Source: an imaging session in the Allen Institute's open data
# A motor cortex cell that fired after the reward it was meant to earn

A mouse won water on 58 consecutive trials of a brain-computer interface task, then began to fail, and won nothing on the last 15. It looks as if she mastered one cell in her motor cortex and then tired of the game. The cell tells a different story. It was usually quiet when its activity could have earned water, and it burst just after the water came. The early success needed little more than measurement noise, and the later failure followed a dimming of the image and a small shift in focus.

The session therefore shows motor cortex receiving rewards that it had done little to cause. On average, different sites were most active at the start, middle and end of a drink, and several of these responses waxed or waned within minutes.

## The circuit and the task

The upper layers of motor cortex combine signals about intended movements, touch and the results of actions. A brain-computer interface tests how flexible this circuit is by making reward depend on one chosen cell, the conditioned cell. In the published version of this task, mice raised that cell's activity 2.2-fold within 40 trials, and brief bursts produced most of the reward spout's travel in the last second before reward (Daie and colleagues, 2026, bioRxiv preprint).

Here a four-month-old female mouse sat head-fixed in a tube while a two-photon microscope followed calcium-dependent fluorescence, an indirect sign of firing, 125 µm deep in primary motor cortex. Twenty hand-picked sites were read out about 19 times a second. A tone began each trial. Whenever the conditioned cell was brighter than a fixed threshold, a spout could step towards the mouth, and greater brightness made it step faster. Ten steps within ten seconds brought it to the position where a lick released water. I call this stretch of the trial the approach. After a reward, the next trial waited until the cell had stayed below threshold for half a second. Five preliminary trials preceded a 22-minute run of 106 trials, 76 of them rewarded. The mouse's previous training is not recorded.

The identity of the sites needs a caution. This mouse carried Dbh-Cre, which gives genetic access to noradrenaline neurons. She had received one virus injection aimed at the locus coeruleus, the brainstem source of cortical noradrenaline, and another at a shallow depth that suggests cortex. The records do not say which indicator each virus carried. The conditioned cell covered about 93 µm², the size of a small cell body, while the smallest sites covered 7 µm² and are probably fragments of dendrites or axons. I treat the conditioned cell as a probable cortical neuron and return to the alternative at the end.

The conditioned cell's fluctuations led the rig's movement signal by about 0.2 s throughout, and more closely matched it than those of any other site. Responses below are percentages of a site's resting brightness, and all come from this one session unless another study is named.

## The conditioned cell bursts too late

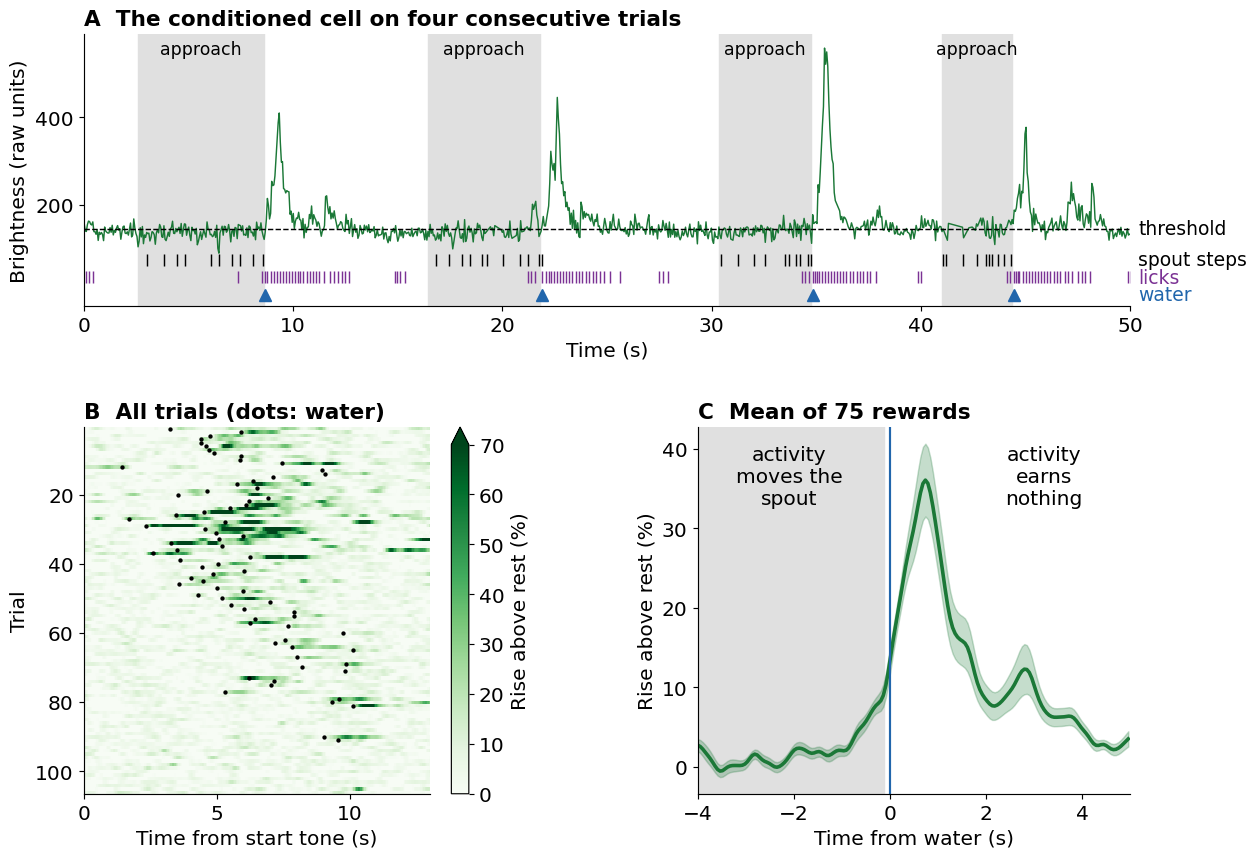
The conditioned cell produced 52 large bursts, meaning peaks at least 40% above rest. None peaked during an approach, although approaches filled 56% of the recording. Forty-five peaked within four seconds after water, where chance would have put about 12. The biggest, among the unusually strong trials in the top panel, reached 250% above rest. The larger ones fell to half their height in about a quarter of a second.

Averaged over rewards, the cell rose by 35%, peaking 0.75 s after the water. During approaches it averaged only 2% above rest. It was brighter after the water than during the approach on 73 of 75 rewarded trials, leaving out the first of the run. The start tone did not excite it, and neither did the end of a failed trial.

A burst that drove the spout home would end the approach and also peak near the reward, so cause and consequence need separating. Such a burst would pack the steps into a final rush. Instead, the last second held on average fewer than three of the ten steps, and held more than half of them on just 2 of 76 trials. The cell did rise modestly, to 7%, in the last half second, and on eight trials a burst began up to 0.3 s before the spout arrived, perhaps supplying a last step or two. Three of the four fastest approaches, lasting 1.3 to 2.5 s, contained rises of over 30%, so the cell occasionally did drive the spout.

The likely explanation is that this cell's strongest input is tied to drinking. The task asked it to produce the very event that normally drives it.

## Noise was enough to bring the spout

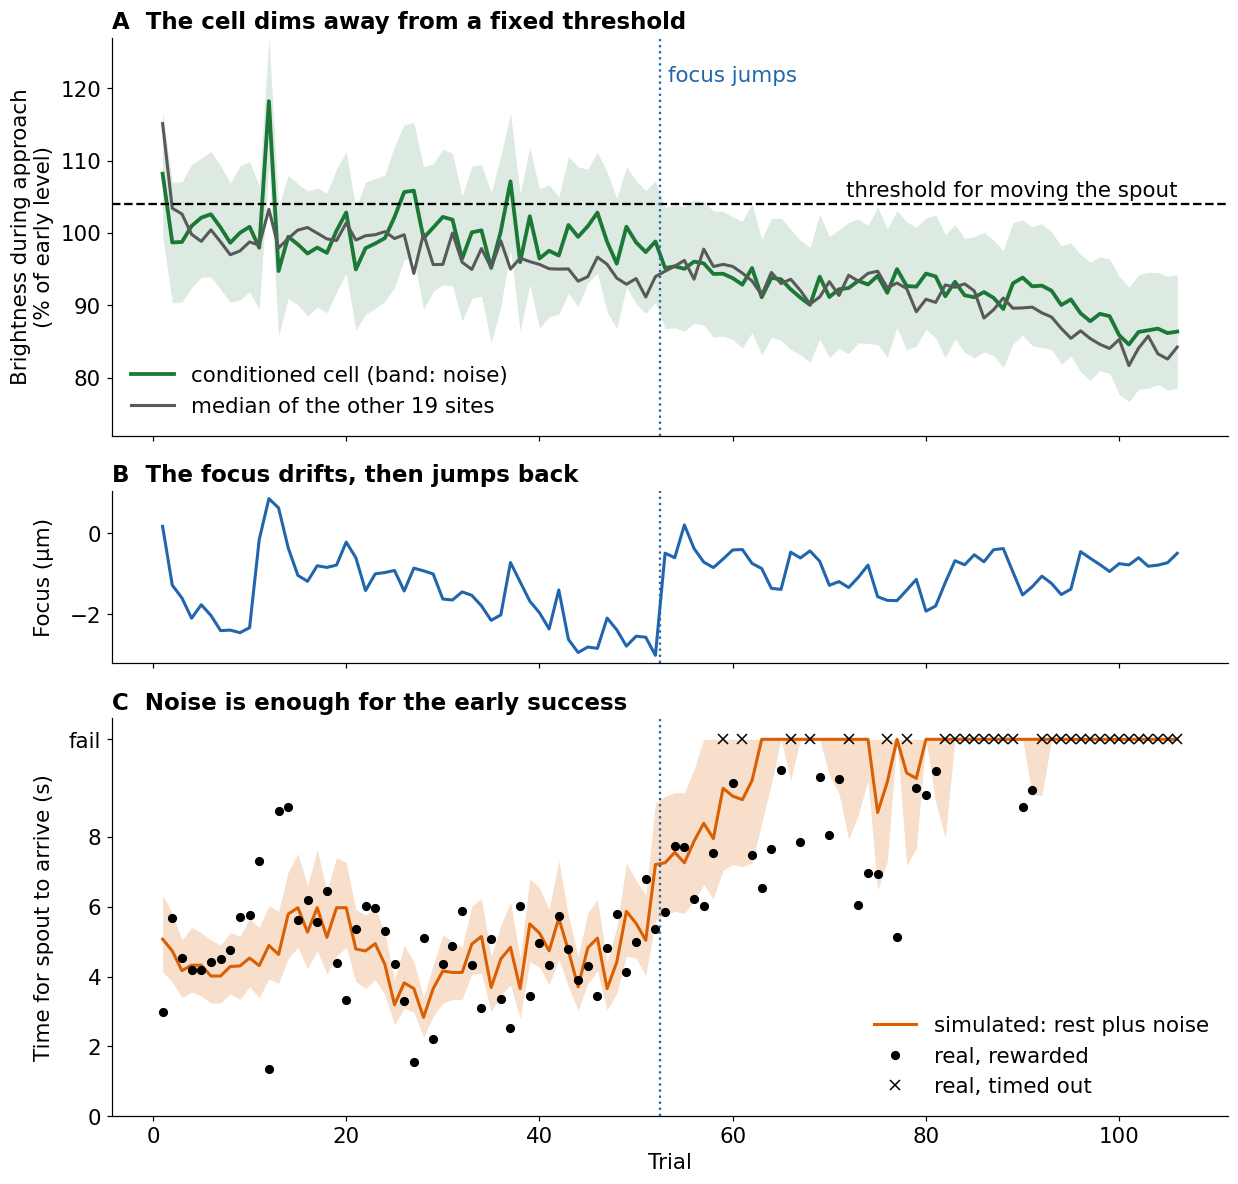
Early in the run, the threshold lay only 4% above the cell's usual brightness during approaches. The measurement jittered from frame to frame by about 8.5%, much of it presumably from the randomness of counting photons. About 31% of frames therefore crossed the threshold. The rig had also been made about three times as sensitive as its first saved setting, so even small crossings produced steps.

The published rule for turning brightness into movement matched the true step count to within one step on 83% of trials, provided that a single bright frame after a pause could trigger a step. Under the same rule, a simulated cell with no bursts at all, only the resting level of neighbouring trials plus random jitter, won 57 of the first 58 trials. Its median approach took 4.9 s, against 5.0 s for the real cell. Nor did the real approaches shorten with practice: they took 4.6 s on the first ten trials and 4.7 s on trials 21 to 40.

Noise is not the whole account. The simulation did not predict which early trials would be fast or slow. On trials 59 to 81, when success was marginal, it won about 7 where the mouse won 16, and over the whole run about 65 against 76. Small calcium signals, background fluorescence or brain movement supplied something extra. The resting level might also include steady, low-rate firing.

Even so, reward at first depended very little on anything the cell did. Reinforcement works by favouring activity that makes reward come sooner or more often. My interpretation is that a spout which arrived regardless gave the circuit little to learn from.

## Success faded with the image

Between the start of the run and its last ten trials, 19 of the 20 sites dimmed. The conditioned cell lost 13% of its brightness and the others a median of 17%. The threshold stayed fixed. The gap up to it widened from half a standard deviation of the noise to two, and the share of frames crossing it fell from 31% to 2.5%.

The conditioned cell did not fade smoothly. It held its brightness through trial 52 while the others lost 6%, probably because the focus was drifting in its favour. Then the focus jumped back by about 2 µm. The cell lost 5%, its threshold crossings halved, and the first failure came six trials later.

After 58 successes in 58 trials, the mouse won 16 of the next 23 and 2 of the last 25. When the recorded signal was brightened by just the amount that the other sites had lost, all 30 failed trials became successes in simulation. Without that brightening, none did. Bleaching of the indicator is the simplest cause of the slow decline, though optical changes or a general fall in activity could contribute.

The mouse did disengage. She licked before the ninth step on 41 of the first 58 approaches, but on only 2 of the 11 failed trials in which the spout came within two steps of its goal. No licks were registered in the final three minutes, though the spout, which senses only contact, then mostly stayed far away. She collected her last two rewards, on trials 90 and 91, within 0.2 s of the spout's arrival, so she still wanted water then. Her withdrawal probably followed the loss of reward, though falling arousal could in turn have deepened the dimming.

## Eight sites divide up a drink

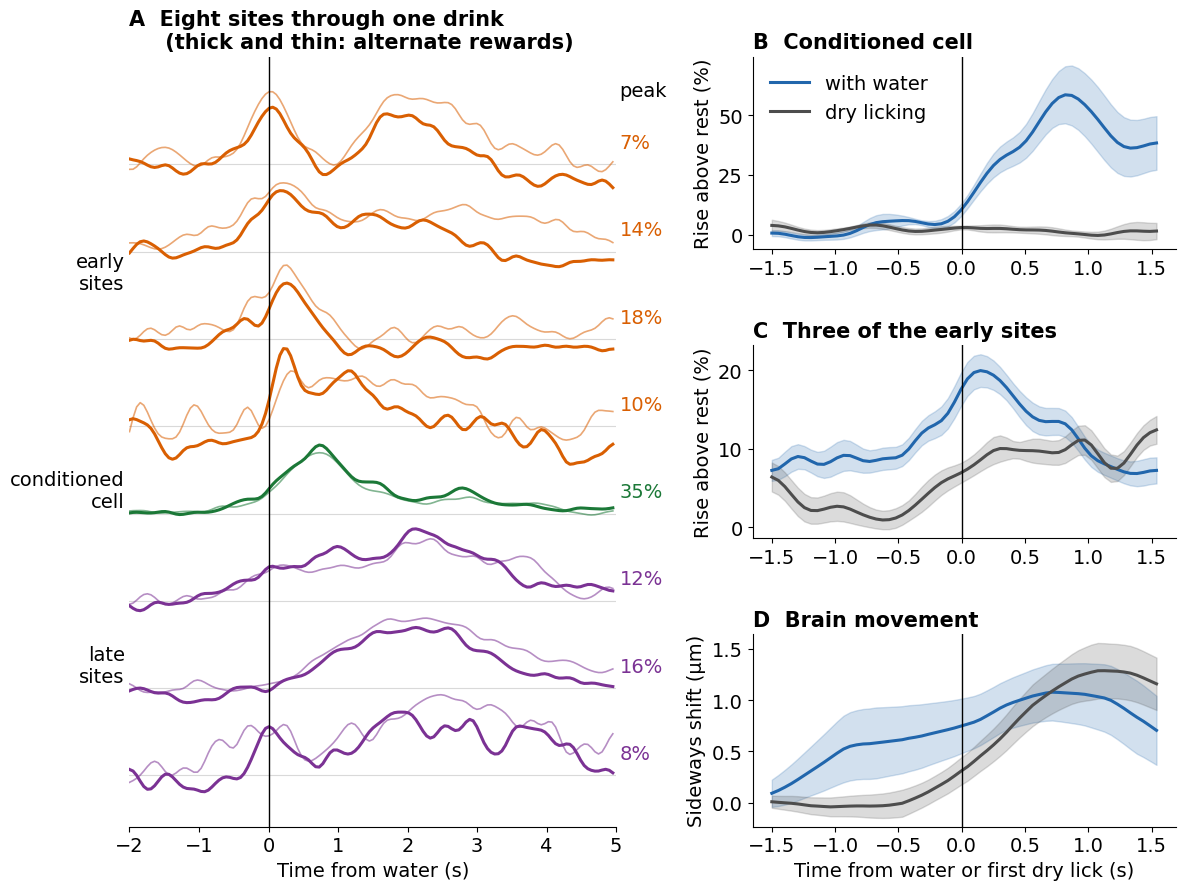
Eleven of the 20 sites had the upward-going fluctuations expected of calcium signals. Eight of these had a response locked to reward that beat time-shifted controls and survived allowance for brain movement, which could account for up to 40% of the sizes given here. Their timing differed widely across a bout of drinking, which typically lasted 2.3 s.

Four early sites peaked within 0.3 s of the water, at 7 to 18%. One of them had a second peak near two seconds. The conditioned cell came next, at 0.75 s. Three late sites peaked at 2.1 to 2.6 s, at 8 to 16%, within half a second of the last lick. The same early, middle and late groups appeared when alternate rewards were examined separately. The strongest late site climbed throughout the drink, so its peak may be calcium accumulating during sustained firing. Another peaked sharply just after licking stopped.

Three of the early sites may be tied to starting a mouth movement. They also rose, by 5 to 9%, when the mouse began licking a dry spout, and by 4 to 6% when the spout withdrew and the next tone sounded. Motor cortex is known to carry detailed licking signals; in its tongue and jaw region, neurons encode lick direction (Mayrhofer and colleagues, 2019, Neuron). A plausible guess is that the early sites here follow the launch of licking, while the late ones follow continued drinking, swallowing or the end of the bout. These small responses could include fluorescence from surrounding fibres. The sites were also chosen by hand, so eight in twenty is not an estimate for the cortex as a whole.

## The conditioned cell distinguishes drinking from licking

On 17 rewarded trials the mouse also made a separate bout of at least four licks that brought no water. The conditioned cell stayed at 1% above rest during these dry bouts, against 46% after water on the same trials. It was higher with water in 16 of the 17 pairs. Eight pairs fell in the surge described below; in the other nine the contrast was 1% against 20%. The brain shifted sideways by about 1 µm in both wet and dry bouts, so that movement does not explain the difference.

Dry bouts were weaker, with about five licks in their first second against seven or eight, and typically lasted only 0.8 s. But on 16 trials the mouse was already licking briskly in the second before the water, and the cell still rose only 6% then, compared with 29% afterwards.

Water usually came just 0.13 s after the spout arrived, which makes those two events hard to tell apart. On four trials the mouse collected it more than half a second late. On three of them the cell stayed at rest until the water and then rose by 16 to 21%. On the fourth it burst as the spout arrived, subsided, and rose again after the water.

The cell therefore seems to need more than tongue movement. It could be responding to fluid in the mouth, to the different way a mouse licks when there is something to drink, or to reward as such. In rat prefrontal cortex, much activity that looks like a reward signal is tied to the act of consumption (Horst and Laubach, 2013, Frontiers in Neuroscience), and that is the more cautious reading here too.

## The response to water triples for a few minutes

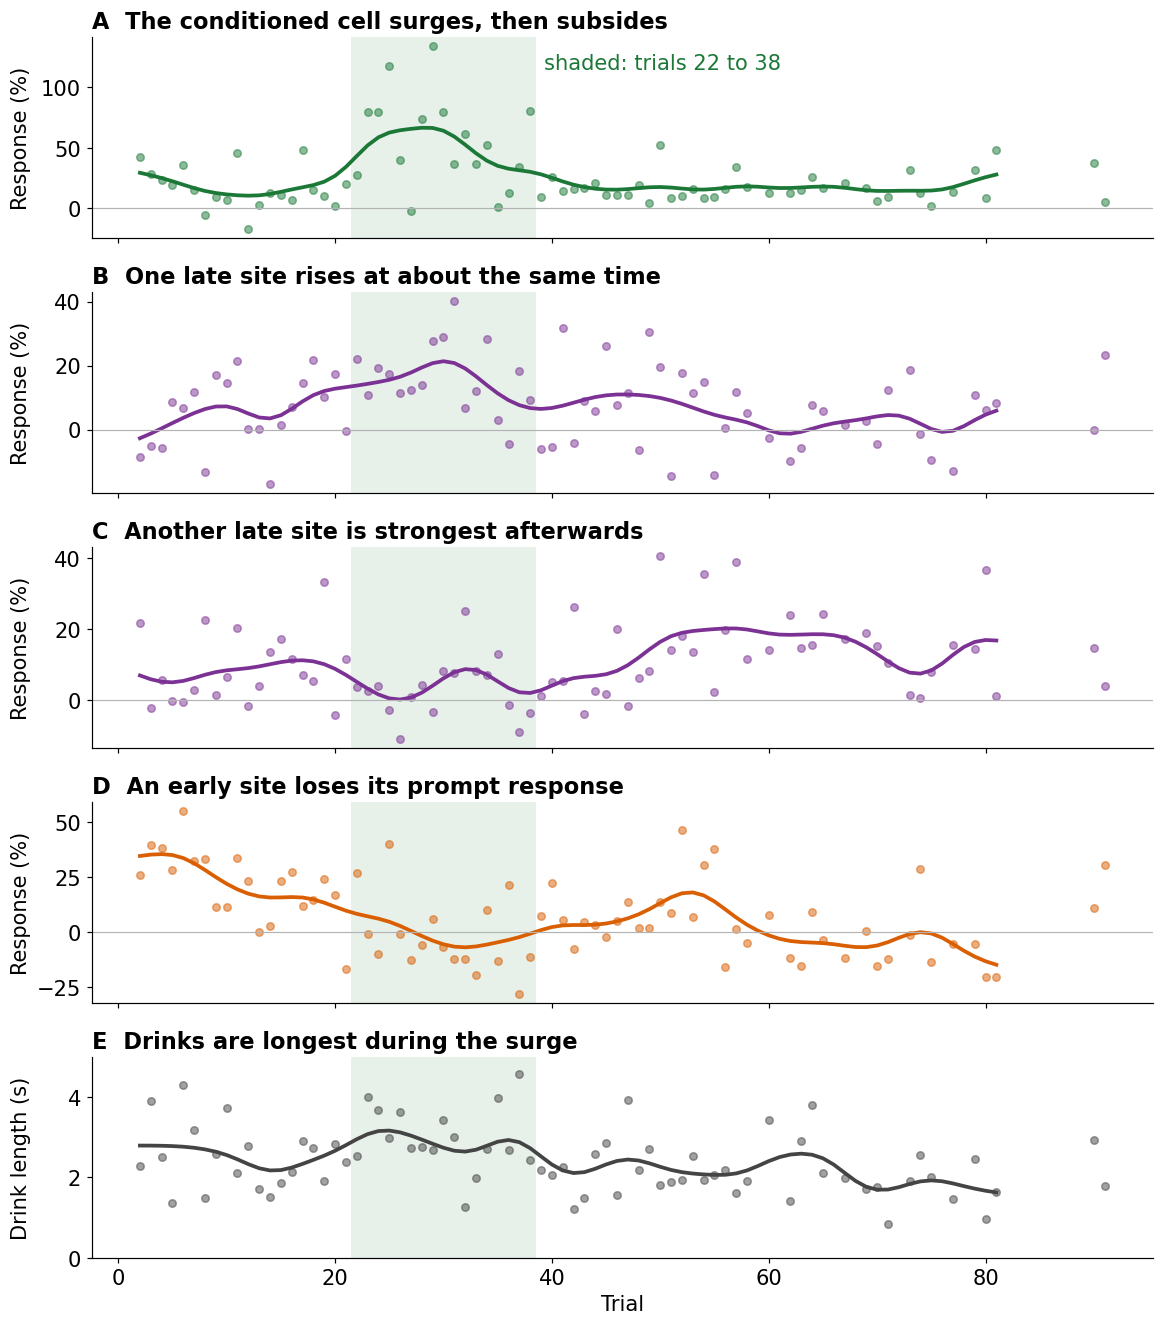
The most unexpected change came about five minutes into the run. The conditioned cell's average response to water went from 16% on trials 2 to 21 to 55% on trials 22 to 38, then fell back to 17%. Those three and a half minutes held 32 of its 52 large bursts. A run this strong rarely arose when trial order was shuffled (p about 0.003, allowing for the freedom to choose the run).

Licking just after the water was steady across the three periods, at 6.4, 6.5 and 6.6 licks a second, but the drinks lasted 2.5, 3.0 and 2.1 s. Length alone does not explain the surge, since 20 equally long drinks at other times gave only 16%. Nor does focus: 23 other rewards imaged at the same estimated depth gave 19%.

The cell's activity during the approach stayed at 2% throughout. The gain thus appeared at the time the cell already preferred and barely spread to the time that mattered. There is a hint of benefit. Approaches took 4.4 s during the surge against 5.5 s before it (p = 0.10), and a larger response tended to precede a faster next trial (rank correlation −0.36). That link weakened to −0.25 (p = 0.07) once slow trends were allowed for.

The conditioned cell did not change alone. One late site also tripled its response, giving 5, 16 and 5% across the same three periods. Another was weakest during the surge and gave 19% on trials 50 to 71, against 7% at other times; it responded most when drinks were short. The third held between 12 and 16% all along. One early site, somewhat sensitive to movement, responded promptly by 24% on trials 2 to 20 and by under 2% thereafter. After the surge it peaked a second later instead, so a site's place in the sequence was not necessarily fixed. A tiny site with no reliable reward response burst about five times a minute before the surge, nine times a minute during it and less than once a minute afterwards.

One guess is that the surge was a misdirected piece of learning. A signal that strengthens inputs active around reward would favour this cell's drinking input, and the gain might lapse because it earned nothing. Daie and colleagues also saw raised activity after reward in conditioned cells. But because other sites and the drinking itself changed in the same minutes, a passing change in the mouse's state or manner of drinking is the simpler reading.

## Most apparent suppression is movement

Four small, bright sites, of 7 to 20 µm², dimmed by 5 to 27% around the reward. They could be mistaken for inhibited cells. But they also dimmed by 8 to 23% within a tenth of a second of spout steps made when no licks were registered, and they tended to dim together. Measured brain movement and one another's signals predicted 40 to 59% of their variation. A structure a few micrometres wide loses much of its signal when it slips slightly out of its measuring window.

One site of cell-body size is a better candidate for real suppression. It dipped by about 4%, most deeply 0.7 s after the water, just as the conditioned cell peaked. It fell on 51 of 75 rewards, and most of the dip survived allowance for movement. Local inhibition recruited during drinking could do this. The dip is small enough to come from a change in focus or background, however, and it did not differ reliably between wet and dry licking.

## What this says about noradrenaline and learning

Noradrenaline axons in cortex share a strong common signal that tracks arousal and movement, with some differences between axons (Collins and colleagues, 2023, eLife). The active sites here behaved largely as individuals. Their median pairwise correlation was 0.11 and the highest was 0.41, only a minority rose at the start of a trial, and they peaked at different moments of a drink. They did share something: nine of the eleven brightened together, by about 10 to 60%, during the run's long first drink. Noise lowers correlations, but the whole pattern fits local neurons and their processes better than a single broadcast input. It does not exclude some sites being axons, and nothing here measures noradrenaline release. Pupil size, body movements and the distances between sites were unavailable, so arousal and spatial organisation remain untested.

The firmer conclusion concerns timing. This cell could produce large bursts, and its response could triple within minutes, yet through 76 rewards that activity stayed attached to drinking. Whether it could have moved earlier under a threshold that demanded real bursts is a question this session never put to it.

